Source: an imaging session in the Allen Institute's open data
# Somatostatin cells that sense whether a moving patch agrees with its background

Somatostatin (Sst) interneurons are often described as the visual cortex's blunt instrument: they add up activity over a wide region and return inhibition in proportion to how much is going on. In this mouse they were far more discriminating. Most of those that looked at a small patch of moving dots responded less when the rest of the screen filled with dots. Many responded best to a full screen when patch and background moved the same way. Two cells in primary visual cortex did the opposite, and with striking precision. They burst when a patch moved against a background streaming from front to back, and were nearly silent for the mirror image of that scene.

The mouse was sensitive to the background too. Without any reward, it set off on about seven in ten trials in which back-to-front motion found it standing still, usually rocking backward before it stepped forward.

## The circuit and the experiment

Sst cells inhibit the dendrites of pyramidal neurons. They are excited mainly by nearby pyramidal cells and inhibited by another class of interneuron, the VIP cells. They are thought to help produce surround suppression, the weakening of a neuron's response when a stimulus spreads beyond its receptive field (Adesnik and colleagues, 2012). Such a circuit could help a moving animal pick out an object from the image motion caused by its own steps.

The mouse, a 101-day-old male, was head-fixed on a disc, where it walked in short, slow bouts. Its Sst cells carried a calcium indicator and were imaged at two depths, between 111 and 251 µm, in each of four areas: primary visual cortex (V1) and the anteromedial (AM), anterolateral (AL) and rostrolateral (RL) higher areas.

After receptive fields were mapped, the mouse watched 2,024 one-second displays of bright dots on black, half a second apart. The dots filled a central patch roughly 25° across, or the whole screen, or formed a patch moving one way on a background moving another. Either all the dots moved together or 60% did, and a few displays had no common direction.

Sixty-three distinct cells gave clear signals. The dots drove 50 of them: 17 in V1, 14 in AM, 12 in AL and 7 in RL. Receptive fields were typically 16° wide in V1 and about 30° wide in the higher areas. Responses below are percentage rises in fluorescence above rest. All measurements come from this one session; published results are attributed, and mechanisms are proposals.

## Sst cells are themselves suppressed by the surround

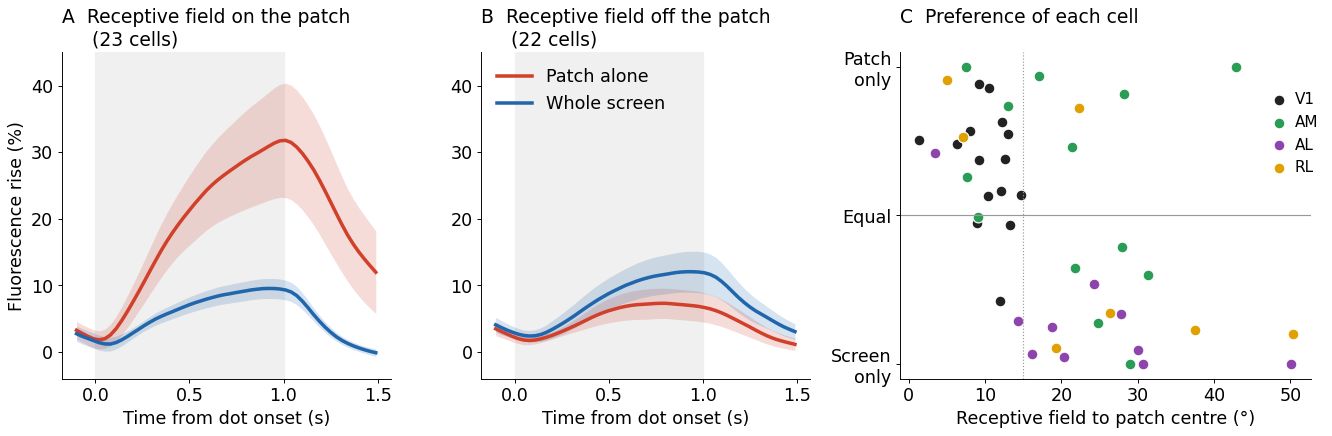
Of 23 responsive cells whose receptive fields were centred within 15° of the patch centre, 18 preferred the lone patch to the whole screen, and only two preferred the screen. The typical cell in this group kept 41% of its patch response when the screen filled. Across the recording, six cells in V1, AM and RL lost more than nine tenths. The strongest, in AM, rose by 128% for the patch and not at all for a full screen of the same dots.

Cells that looked elsewhere behaved as the textbook says: 17 of 22 preferred the whole screen, which for many was the only one of the two displays to cover their fields. This produces a misleading contrast between areas. Twelve of the 17 V1 cells preferred the patch, while 11 of the 12 AL cells preferred the screen. But the V1 cells happened to look at the patch, and most AL cells looked past it. Among higher-area cells that did look at it, six of eight preferred it, much as in V1. Position does not explain everything, since five off-centre cells also preferred the patch. Four of these were AM cells with very wide fields.

The suppression appeared within 0.15 s, before the pupil reacted to the brighter screen at about 0.3 s. It was present, though weaker, when the mouse stood still.

Dipoppa and colleagues (2018) found with gratings that Sst cells show size tuning when the stimulus is well centred on them. This session suggests the same for moving dots and for higher areas. The likely mechanism is a loss of excitation: a wide stimulus quietens the local pyramidal cells, and the Sst cells that depend on them follow. Some of the loss may begin in the retina, because a screen full of dots also delivers far more light.

## Nearly half the cells prefer a patch that moves with its background

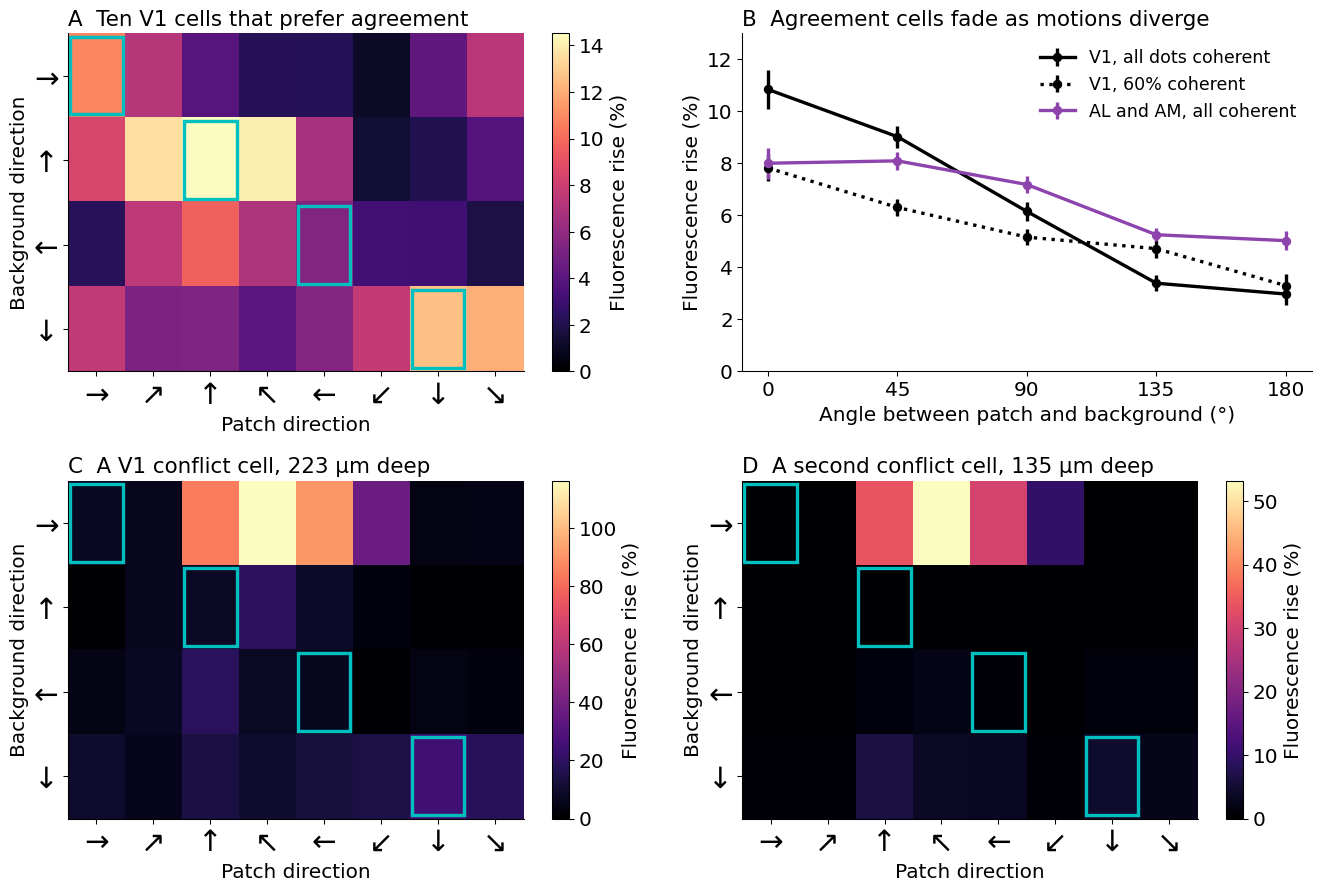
In the three coloured maps, outlined squares mark displays in which everything moved the same way. The rightward arrow is front-to-back motion, assuming the usual placement of the screen.

With patch and background both fully coherent, 23 of the 50 responsive cells responded more the closer the two directions were. Only three leaned the other way. The agreement cells numbered ten in V1, eight in AL, five in AM and none in RL. The ten in V1 rose by 10.8% for uniform motion, 9.0% when the patch deviated by 45°, 6.2% at a right angle and 3.0% when it opposed the background. The nearly threefold drop between 45° and 180° recurred in trials that had played no part in choosing the cells. In AL and AM the decline was gentler, from 8% to 5%.

These cells were doing more than adding up one favourite direction over a large area. In seven of the ten V1 cells, the better patch direction reversed when the background reversed. An upward patch beat a downward one on an upward background, and lost to it on a downward background. Walking, pupil size and eye position did not account for the preference.

The rule had limits. In V1 it held for upward, downward and front-to-back backgrounds but failed for the back-to-front one. It also weakened when only 60% of the dots moved together, remaining clear in the V1 average but detectable in just four individual cells. And uniform motion was only the best of the full-screen displays: on average, the ten V1 cells responded about twice as strongly to the lone patch.

With gratings, a surround of a different orientation is known to recruit VIP cells, which inhibit Sst cells and so release pyramidal neurons (Keller and colleagues, 2020). The same circuit, working on direction, could explain this result. However, nearly all the mapped V1 fields straddled the edge of the patch, so the two motions probably met inside the receptive field itself. Each Sst cell may simply pool several groups of pyramidal cells, each most active when its own direction continues across that edge. Either way, in a scene full of motion these cells should supply most inhibition where the motion is uniform and withdraw it where something moves differently.

## Two V1 cells detect one particular conflict

Two cells, shown in the lower maps, broke that rule spectacularly. Both needed a background flowing from front to back, together with a patch moving upward, forward or between the two.

The deeper cell rose by 97% for these combinations. It gave 8% for that background alone, 8% when the whole screen moved in the patch's directions, and 13% for the same patches on other backgrounds. The shallower cell rose by 39% for the combinations and by 2% or less for each of those controls. Mirroring the scene left the two cells with 11% and nothing. Lowering coherence to 60% removed more than four fifths of their response.

The effective background did more than lift suppression. It doubled the deeper cell's response to the lone patch and raised the shallower cell's about sixfold. Among 28 pairings of patch and background, the same three came top for both cells in each of two independent halves of the trials. The cells responded whether or not the mouse was walking, and throughout the session, though less strongly towards the end.

They were separate neurons, 117 µm apart sideways and 88 µm apart in depth, with very different responses to the lone patch. Yet over the 66 effective trials their responses rose and fell together, with a correlation of 0.81. They may share input from a small group of pyramidal cells that already signals this conjunction. Their bursts were large enough to reverse the average of all V1 cells, which favoured conflict when the background ran from front to back.

Front-to-back flow is what an eye sees when its owner walks forward, and V1's VIP cells favour that direction at low contrast (Millman and colleagues, 2020). A patch moving against such flow would usually be something with motion of its own. It is tempting to guess that these cells belong to a circuit for noticing such objects. Two cells in one mouse show that the selectivity exists, but cannot say how common it is.

## Back-to-front motion makes the mouse walk

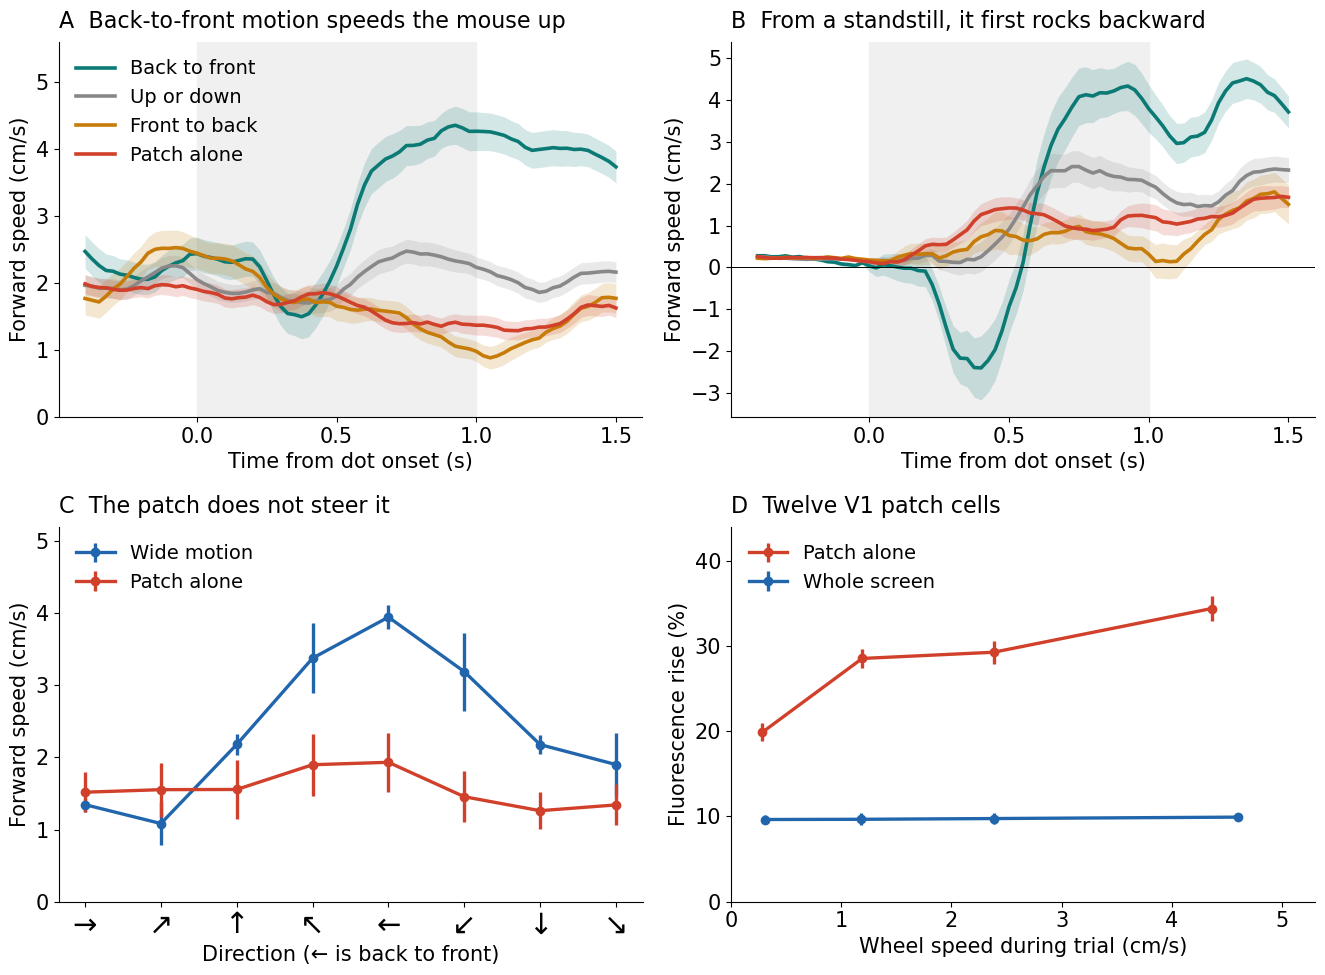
About 0.55 s after the scene began to stream from back to front, the mouse sped up. It averaged 3.9 cm/s over the next second, against 2.2 cm/s for vertical motion and 1.3 cm/s for front-to-back motion. Starting from a standstill, it set off on 71% of 52 back-to-front trials and on 13% of 61 front-to-back trials. Vertical motion set it off about half the time and the lone patch about three times in ten, so front-to-back flow seems to have held it back.

The forward steps were not its first reaction. On about seven in ten of the back-to-front trials that found it standing, the mouse first rocked backward by a centimetre or so, beginning about 0.25 s after the dots appeared. It often rocked like this before other starts too, but later and at less predictable moments.

The walking was graded. It varied smoothly with direction, and the gap between the two horizontal directions shrank from 2.6 to 1.5 cm/s at 60% coherence. It did not fade over 50 minutes. The direction of the patch, alone or on a background, had no detectable effect.

Back-to-front flow is what a mouse would see if it were slipping backward, so stepping forward could be a reflex for holding position. A startle fits at least as well, since the first movement was backward and the pupil stayed wider on those trials. Nothing here shows that the imaged cells cause the steps. The result matters for reading their activity, because even in passive viewing the stimulus set the animal's state.

## Walking strengthens the response to the patch

Walking increased the patch response in 22 of the 24 cells that preferred the patch. At matched times in the session, the 12 such cells in V1 rose by 20% when the mouse was still and by 34% when it moved faster than 3 cm/s (last panel above). Their response to the whole screen stayed at 9–10% in both states. Walking therefore widened their preference for the patch from about twofold to about three and a half times.

The contrast appeared in both halves of the session. It also held, more weakly, when speed was judged before the dots could have moved the animal. Responses to wide motion had no common rule: of 41 cells, 17 were strengthened by walking and 12 weakened. Seven of eight AM cells went up, and four of five RL cells went down.

Dipoppa and colleagues found that running boosts Sst responses to large gratings, which makes the flat response to the whole screen unexpected. Their large gratings were 60° across, though, smaller than this screen, and this mouse only ambled. A plausible account is that walking raises both local excitation and surround suppression, so that the gain shows only when the surround is empty.

## The direction of the scene is reported widely, that of the patch mainly in V1

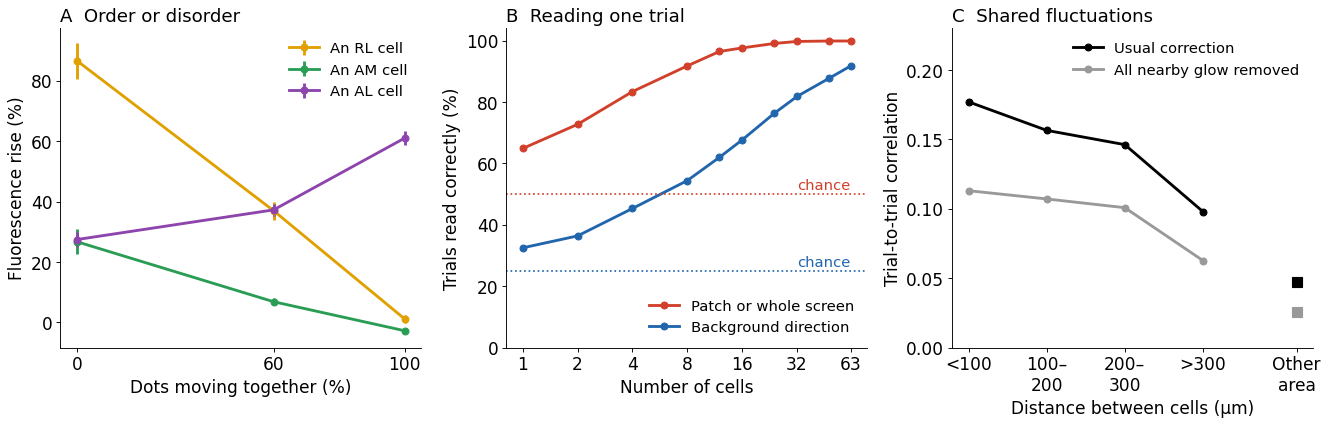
Forty-three of the 50 responsive cells were tuned to the direction of whole-screen motion. Only about ten were tuned to the direction of the lone patch, nearly all of them in V1. On single held-out trials of fully coherent motion, the V1 cells identified which of eight directions was shown 36% of the time for the screen and 32% for the patch, where chance is 12.5%. The higher-area cells together reached 57% for the screen, or about 45% in groups as small as the V1 sample, and only 14% for the patch. Several of them responded vigorously to the patch while saying almost nothing about where it was heading.

Eight randomly chosen cells were enough to tell patch from whole screen on 92% of trials (middle panel). Direction was spread more thinly. One cell identified which of four fully coherent backgrounds was present on 32% of trials, 16 cells on 68% and all 63 on 92%. The cells were not simply echoing the walking. Accuracy stayed at 90% when the mouse barely moved, whereas wheel and eye measurements alone gave about 40%.

Part of the difference between areas reflects where the cells looked. The eight higher-area cells centred on the patch gave its direction on about 18% of trials, not far below the 25% for eight V1 cells. Larger receptive fields may explain the rest, since a cell that pools widely needs many dots before a weak directional bias adds up.

## Some cells want orderly motion and others want disorder

Twenty-seven of the 50 cells responded more to fully coherent wide motion than to 60% coherence, including 18 of the 26 in AL and AM. Eleven preferred the noisier display. These preferences survived allowance for walking and pupil size.

The extremes were far apart (left panel). One AL cell climbed from 27% for incoherent dots to 61% for coherent ones. One RL cell fell from 87% to 1% over the same range, and even its best coherent direction gave only 20%. Just one of the seven RL cells favoured coherence, although so few cells cannot characterise an area.

Sensitivity to coherent motion is known to be widespread in mouse visual cortex (Sit and Goard, 2020). A preference for disorder could arise if a cell pools inputs tuned to many directions, each suppressed when its neighbours see the same motion. Incoherent dots would then excite all of those inputs at once and suppress few of them.

## Fluctuations are shared within an area more than between areas

When the same wide display was repeated, cells in one area tended to run high or low together (right panel). Their correlation averaged 0.15 after allowing for walking, pupil, gaze and slow drift, against 0.05 between areas. It declined from 0.18 for neighbours within 100 µm to 0.10 beyond 300 µm, most clearly in V1 and not at all in AL. Depth hardly mattered: pairs at the same depth gave 0.15, and pairs about 100 µm apart in depth gave 0.14. Removing all the glow from surrounding tissue lowered the correlations by a third to a half but kept the pattern.

The sharing depended on the display. V1's patch cells correlated at 0.29 during the lone patch, which drove them hard, but at only about 0.15 during wide motion, no more than other neighbours. The two conflict cells did form a tight pair, correlating at 0.58 across all wide displays but at only 0.10 with the agreement cells around them.

This suggests a broad pool of excitation shared through the upper layers, with more selective inputs laid over it. Chance differences in the arrangement of dots from trial to trial could also contribute, especially in a small patch.

## How far this goes

The cells are the brightest and most active of the labelled population, and this mouse line also marks a small minority of fast-spiking interneurons (Hu and colleagues, 2013). Any one unusual cell could be of that type. Screen light leaked into the images and was subtracted. The suppression, agreement and conflict effects all survived removal of the surrounding glow as well. The focus appears to have shifted between the mapping and the dots, though the maps still predicted which cells would answer the patch.

Responses also faded. In the last ten minutes, V1 patch cells gave 39% of their initial patch response but 65% of their initial response to wide motion. Bleaching should have affected both alike, so habituation probably contributed, and the sizes quoted here are averages over a changing state.

Within those limits, neighbouring Sst cells plainly did not carry one common signal. Side by side in V1, some favoured a patch that moved with its background, and two marked one specific way in which it did not.

